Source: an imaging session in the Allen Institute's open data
# A motor cortex neuron that was rewarded whether it fired or not

A thirsty mouse was supposed to bring a water spout to its mouth by activating one neuron in its motor cortex. It collected water on all 78 trials. Yet the neuron was quiet about nine tenths of the time, and the spout would have arrived without it, because the threshold was so low that the cell's resting glow and the recording's own noise pushed it forward.

This accident shows what a patch of motor cortex does when success is guaranteed and firing buys only a little time. The chosen neuron kept largely apart from the cells around it. It fell nearly silent during drinking and gave most of its longest bursts just afterwards, when they only delayed the next trial. On a few late trials it also burst strongly soon after the start tone. Its neighbours followed the approach of the spout in much the same way whatever was moving it. Partway through each drink many changed state, at times tied to the water and not to the end of licking.

## The circuit and the task

The cells lay 150 micrometres deep in primary motor cortex, in the upper part of layer 2/3. Neurons in this layer combine input from sensory cortex, frontal cortex and thalamus. They excite one another and drive the deeper cells that send commands towards the brainstem and spinal cord.

Two-photon microscopy followed the fluorescence of 23 hand-picked cells, 58 times a second, through 104 seconds of rest and about 13 minutes of the task. A brief brightening, called a transient here, is the usual sign of a burst of spikes. The mouse was a male of about 16 weeks from a line carrying the gene-editing enzyme Cas9. The records name no edited gene, indicator or cell type. They do not give the stage of training either, although the mouse licked ahead of the water from the first few trials and so seems to have known the apparatus.

One cell, the conditioned neuron, controlled the spout. The other 22 are called its neighbours here, meaning only that they shared the field of view. Each trial began with a tone and the spout 7 mm away. The further the conditioned neuron's fluorescence rose above a threshold, the faster the spout advanced. If it arrived within 10 seconds, a lick released water. The spout withdrew after a pause of at least three seconds, once the neuron was quiet.

In published work on this task, mice raise the conditioned neuron's activity within tens of trials while most other cells change little. Brief bursts produce most of the spout's travel in the last second before reward (Daie and colleagues, 2026, bioRxiv preprint). This session went differently.

## 1. The neuron's transients saved time but were never needed

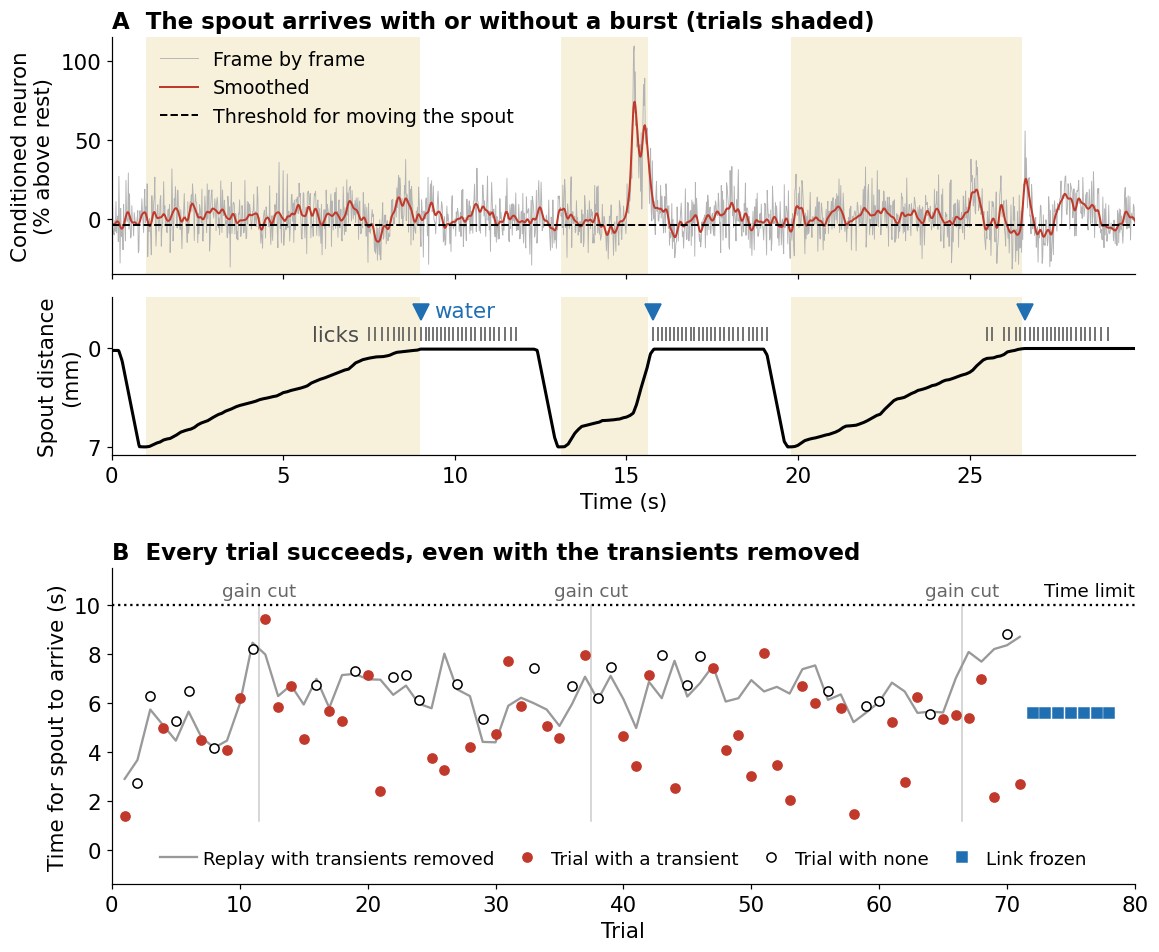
The conditioned neuron produced 96 clear transients during the task. They typically lasted 0.6 seconds and peaked about 40% above its resting brightness. They came 7.7 times a minute, close to the 6.3 a minute seen at rest.

The threshold for moving the spout, however, sat about 4% below that resting brightness, so even a quiet neuron pushed gently. The signal also flickered by about 11% from frame to frame. Upward flickers advanced the spout and downward ones could not pull it back. The spout therefore crept forward like a ratchet.

Apart from brief stalls, the neuron was connected to the spout for the first 71 trials. On average, only 23% of the spout's travel happened during transients. Twenty-five trials contained no transient at all and were rewarded anyway, after a median of 6.7 seconds, against 5.0 seconds for trials with one. When the recording was replayed through the control rule with every transient removed, the spout still arrived in time. Artificial noise of the same size, at the same resting brightness, succeeded on more than 99% of simulated trials. Both flaws were needed: the low threshold alone would have won at most 60% of trials, and the flicker alone about a quarter.

The gain between fluorescence and spout speed was cut three times, to half its starting value, and the mouse still never missed. What the neuron could influence was the wait. Its transients saved a little over a second per trial on average. The perfect score therefore says nothing about skill, and any learning had to rest on getting water sooner.

## 2. Large early bursts appeared on a few late trials

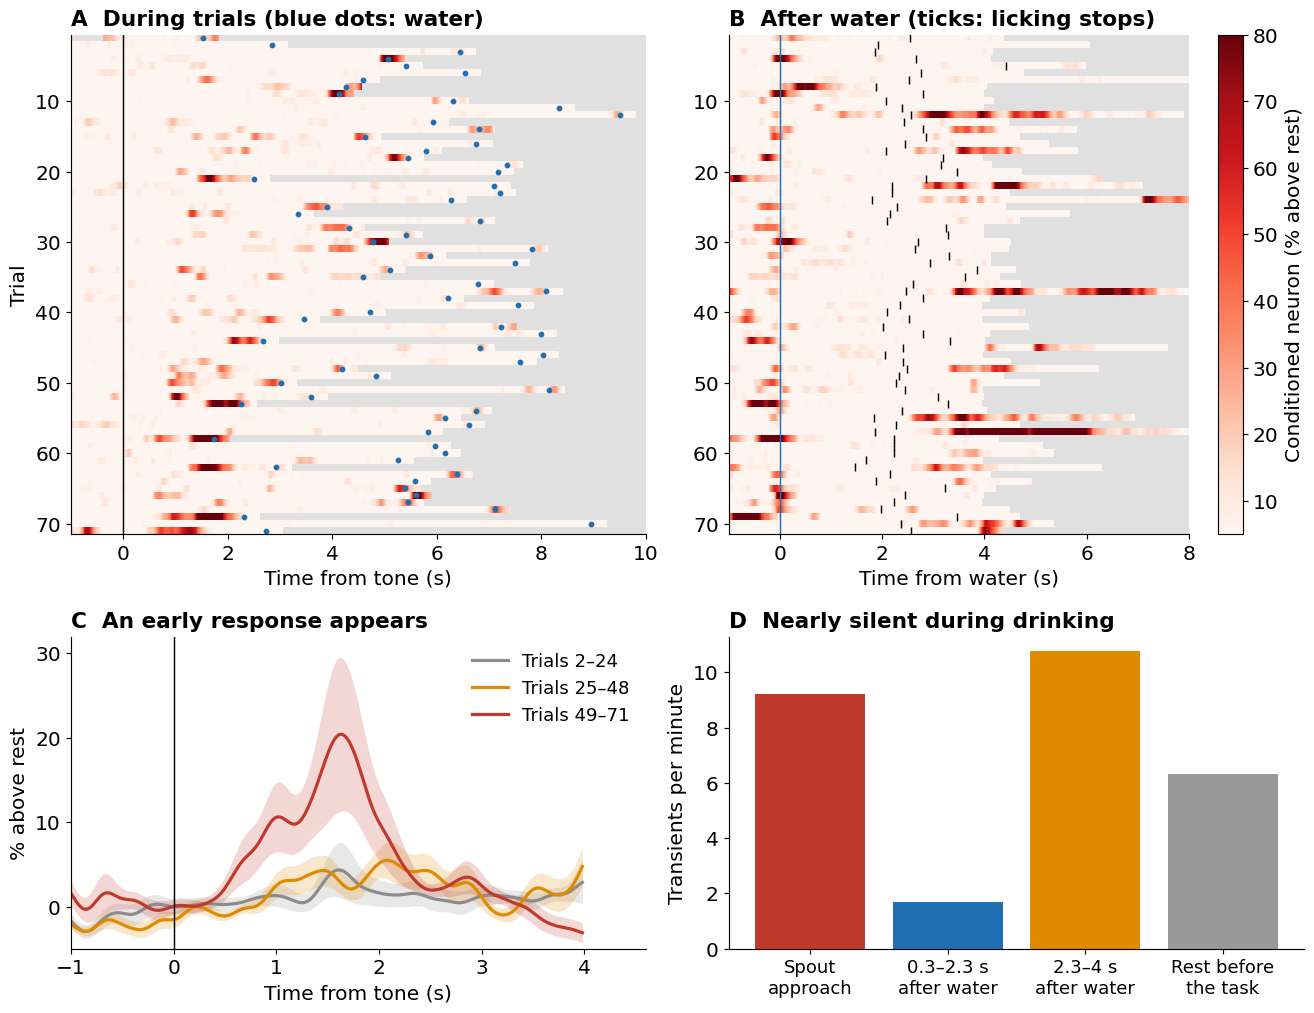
As the session went on, the conditioned neuron became more active soon after the tone. Its mean signal over the first three seconds of a trial was 1.2% above resting brightness in the first third of the session, 2.3% in the middle third and 7.2% in the last. This was the steepest upward trend among the 23 cells. The late response peaked about 1.6 seconds after the tone. Trials with a transient in those three seconds rose from about a third to a half, and the four bursts that doubled the cell's brightness there all came in the last third. The share of spout travel made during transients rose from 13% to 33%. The resting brightness also crept up by a few percent, which sped the spout, but the activity is measured from that moving baseline.

The evidence for learning is nonetheless weak. Five of the last 23 trials supplied three quarters of the late response, and the typical late trial stayed near 2%. The rank correlation with trial number was about 0.2 to 0.3, depending on how resting brightness is defined (p from 0.005 to 0.14). The trend was not reliable over whole trials, nor in the last second before the spout arrived, where the published study found it. The neuron also began the task below its average level during the rest period, so part of the rise may be recovery. Arrival times did not shorten overall, though the gain was falling at the same time.

The largest early burst of all came on trial 72, just after a fault had frozen the control signal and cut the neuron off from the spout. It began half a second after the tone and ran for over three seconds. Nothing like it followed on the next four trials.

One plausible mechanism is that an early burst, followed by a sudden lurch of the spout and prompt water, strengthens whatever input caused the burst. If so, a shorter wait can shape a single neuron even when reward is certain. A handful of trials in one cell can only suggest this.

## 3. The same neuron paused for drinking and burst afterwards

The conditioned neuron's clearest pattern came after the spout had arrived. From 0.3 to 2.3 seconds after water, it began only 4 transients in the whole session, where randomly shifted timing predicts 18 (p < 0.001). During the approach it had averaged 9.2 a minute, and about twice that in the last millimetre. The rate fell to 1.7 during drinking. It then rebounded to 10.8 over the next second and a half or so, as licking ended. The brain moved during drinking, but bursts remained plainly visible at other times when it was similarly displaced.

While the neuron controlled the spout, its four longest bursts, lasting 2.4 to 5.2 seconds, all came after drinking. That pause made up less than a fifth of the session but held half of all the neuron's transient signal. The approach filled about half the session and held only 31%.

These bursts were costly, because the next trial waited for the neuron to fall quiet. On the 16 trials with a transient in the pause, the spout withdrew a median of 5.5 seconds after water instead of 3.5. This rule also stretches the pause around each burst and so inflates the pause's share of the signal. It does not affect the rebound rate, which comes from a fixed window.

The bursts tended to follow short drinks: licking had stopped 2.2 seconds after water on those trials and 2.5 seconds on the others (p = 0.002). A reasonable guess is that the cell belongs to some action or posture that competes with drinking, such as a paw or face movement. It would be held down while the mouse drinks and released when it stops. The early bursts could then be the same action brought forward into the trial. Body movements were not available to test this.

## 4. The neighbours followed the spout, whatever moved it

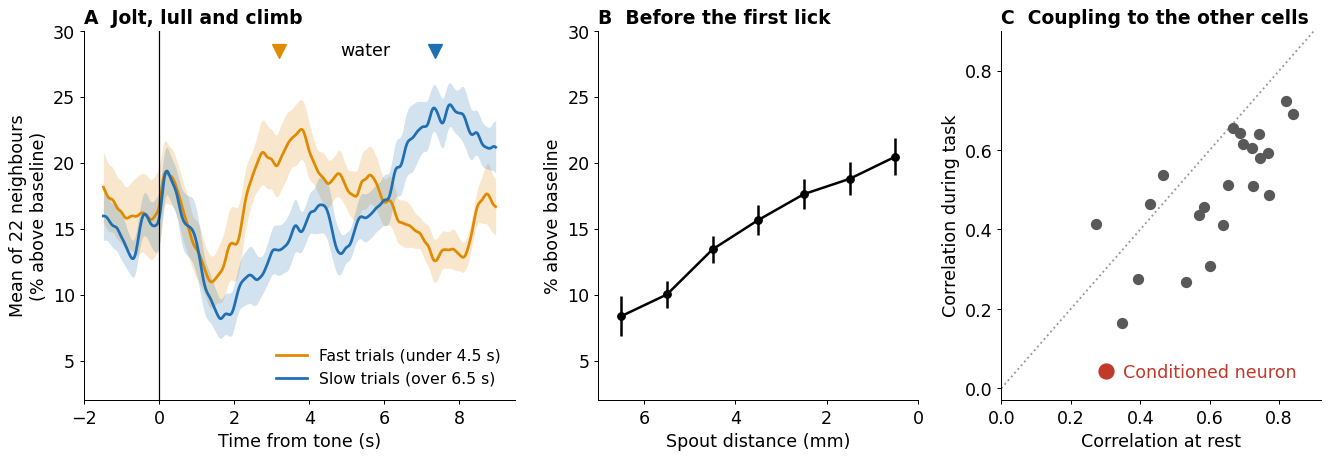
The neighbours went through three phases on each trial. Their values are percentages above each cell's dim baseline, and their average stood at about 15% just before the tone.

First came a jolt. Within about a tenth of a second of the tone, which is also when the spout set off, the average jumped, and 9 of the 22 cells rose reliably. The conditioned neuron did not. A lull followed, one to two seconds after the tone, when the average sank to 11% and at least six cells fell reliably below their level before the tone. Then activity climbed, reaching 25% as water arrived. Eighteen of the 22 cells rose between the lull and the last second of the approach. Thirteen had already risen before the tongue first touched the spout, though licks that fell short would have gone unrecorded.

The climb came early on fast trials and late on slow ones. Between the end of the jolt and the first touch, the average rose from about 8% with the spout 6 to 7 mm away to 20% in the last millimetre. Distance predicted activity on held-out trials better than elapsed time did, explaining 9% of the variance against 3% or less. That advantage was only marginal from trial to trial, and most moment-to-moment activity followed neither.

The climb survived the loss of control. For the last seven trials, with the signal frozen, the spout glided in at constant speed in 5.6 seconds regardless of the neuron. The tongue first touched it 0.63 seconds before water, against 0.65 earlier. In the five of these trials that were imaged, at only five frames a second, the neighbours climbed at least as strongly as usual. Their pattern around water matched their usual one with a correlation of 0.76, where ordinary five-trial blocks gave 0.54 to 0.82. Earlier trials with and without a transient in the conditioned neuron also gave similar patterns (0.86).

A mouse that was still trying to move the spout might look just the same, so the order of events says more. On 29 trials the conditioned neuron burst in mid-approach. The neighbours were no more active than usual before or during the burst. They rose about four percentage points above their usual level only a second or so later, once the spout had lurched closer.

The climb thus seems to follow the spout and not to drive it. It probably reflects sensing the spout and getting ready to lick. The lull could be the mouse holding still after the tone. Arousal, whisking and posture could all change on this schedule, and this recording cannot separate them.

## 5. The conditioned neuron was the most independent cell in the field

Most cells rose and fell together. During the task a typical neighbour had a correlation of 0.51 with the average of the other cells. The conditioned neuron's was 0.04, the lowest of all 23. It was already among the least coupled at rest, at 0.30 against a typical 0.66. Rare firing is probably not the whole reason, because the three most sparsely active neighbours had task correlations of 0.16 to 0.49.

Its bursts were nearly private. Only two neighbours clearly brightened with it, by 4 to 6%, and mostly because they were active at the same stage of the trial. Its late-session response even peaked during the neighbours' lull. A general surge of arousal is thus a poor explanation for that response.

The mean correlation between pairs of cells was 0.39 at rest and 0.26 in the task, but starting the task changed little. Without one ten-second surge the resting value was 0.33, close to the 0.30 of the task's first half. The cells loosened mainly in the second half, to 0.21. Light from surrounding axons and dendrites probably inflates all these values.

In the deep layers of rat motor cortex, strongly and weakly coupled neurons coexist, and the weakly coupled ones are more closely tied to body movement (Kells and colleagues, 2019, Nature Communications). That fits the guess that this neuron serves a particular action. Its independence may also reflect how it was picked, since the published protocol favours active cells with little response to the tone.

## 6. The circuit changed state partway through each drink

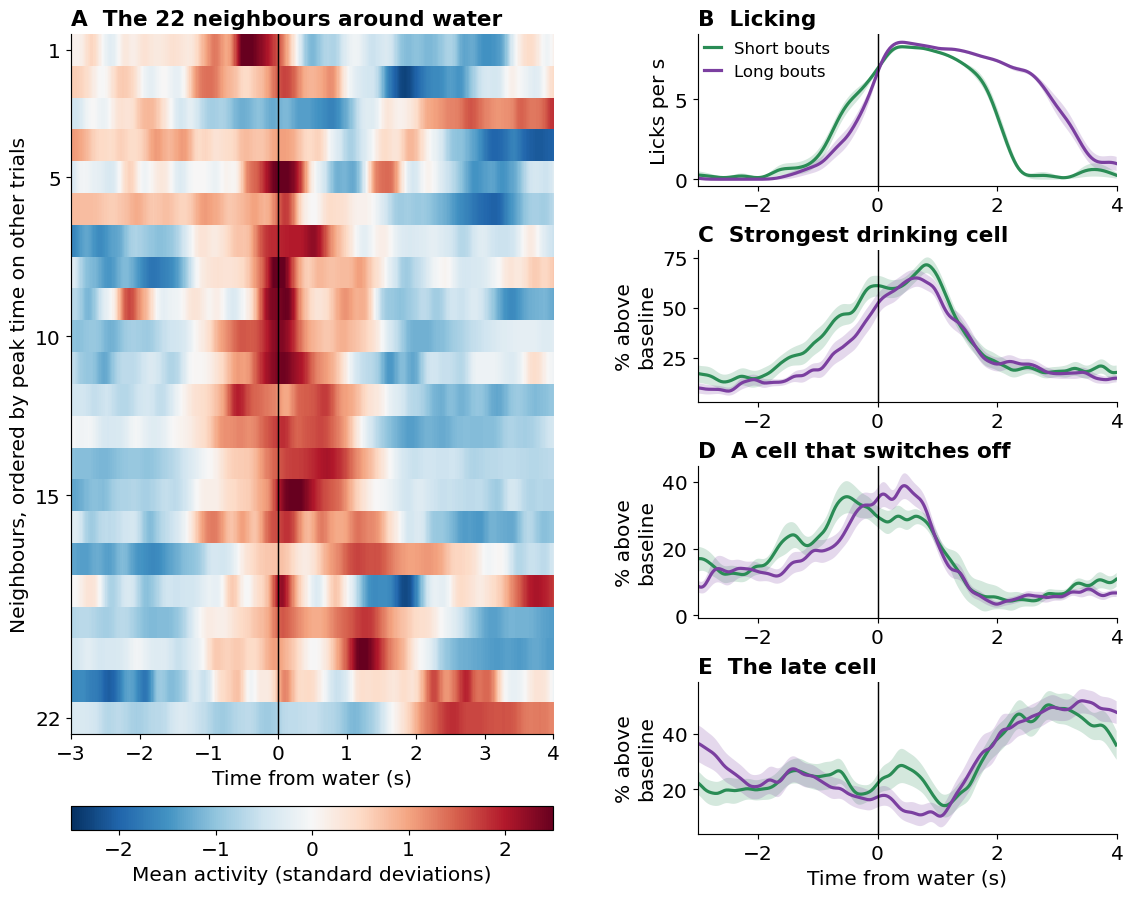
Twelve of the 22 neighbours were more active in the first second of drinking than during the approach a couple of seconds earlier. The strongest rose from 17% to 64% above baseline, and it rose on 69 of 70 trials. Most of this rise came before the water, and only four cells climbed reliably further once it arrived. The state was short-lived. By two to three seconds after water, 13 neighbours had fallen reliably from their early drinking level and three had risen.

The change was abrupt in the clearest cells. One was halfway off 1.15 seconds after water, and the strongest drinking cell was halfway off at 1.35 seconds. Others faded at times from about 0.9 to 2.2 seconds. An unusual late cell did the reverse. It stayed low through the approach and early drinking, was halfway on at about 1.7 seconds, and reached 47% above baseline, twice its approach level. It then faded into the start of the next trial. During this handover the mouse was still licking 7.6 times a second.

Natural variation in drinking separates the water from the licking. In the shortest third of bouts, licking ended about 2.1 seconds after water, and in the longest third about 3.2 seconds after. None of the three clearest cells shifted to match. Each switched within 0.2 seconds of the same moment in short and long bouts. The strongest drinking cell also rose only a third as much at the start of 19 extra bouts of licking between trials as at the start of bouts that led to water.

These cells therefore do not simply report that the tongue is moving. They distinguish stages within a continuous run of licks. One possible cause is that the drop is gathered in about a second, after which the mouse swallows and licks an empty spout. The early cells might follow the vigorous licks that reach for and collect water, and the late cell the change of jaw or posture that follows.

Brain movement is a serious rival here. The tissue shifted in depth by roughly 13 micrometres, most strongly 1 to 1.5 seconds after water in short and long bouts alike, just when the cells switched. But the handover remained at moments when the tissue was in place: the two early cells fell from 62% to 19% and from 36% to 5%, and the late cell rose from 17% to 48%. Movement did distort the late cell's onset. At 1 to 1.5 seconds it read 29% with the tissue in place and 2% with it displaced. The handover appears to be neural, but that cell probably starts earlier than its average suggests.

## 7. A few cells were suppressed, and many followed the task only faintly

Three neighbours dimmed as drinking began. The clearest resembled the conditioned neuron: its average fell from 19% above baseline during the approach to 8% in the first second of drinking, then recovered to 18%. It was also the second most independent cell. Its average rests on occasional large transients, so its exact time course is uncertain. The other two dipped only slightly at first and kept falling as the drink went on, one from 33% to 15% and the other from 14% to 8%.

Local inhibition driven by the drinking cells could do this, as could the loss of an input present during the approach. Small dips deserve caution, because changes in blood vessels can alter two-photon signals by amounts comparable to neural activity (Yogesh and colleagues, 2025, eLife).

Nearly every neighbour changed reliably at some stage of the trial, but the strength varied widely. The timing of tone and water predicted about 40% of the strongest drinking cell's fluctuations, 8% of a typical neighbour's and under 2% in eight cells. In about half of those eight, brain motion predicted more. Their faint ripples may be background light from surrounding tissue.

## What this circuit was doing

In this mouse, most of the sampled layer 2/3 cells tracked the course of a reward, a few strongly and many faintly: its announcement, its approach, its collection and its aftermath. They did so whether the spout was driven by a burst, by resting glow and noise, or by a stuck signal. The one cell wired to the spout stood largely outside that shared activity and had a habit of its own, quiet during drinking and active afterwards. Its few large early bursts could be the beginnings of reinforcement when the only prize is time, or an unrelated change in the mouse's habits. These proportions describe 23 chosen cells in one short session, and they may not hold for the layer as a whole.

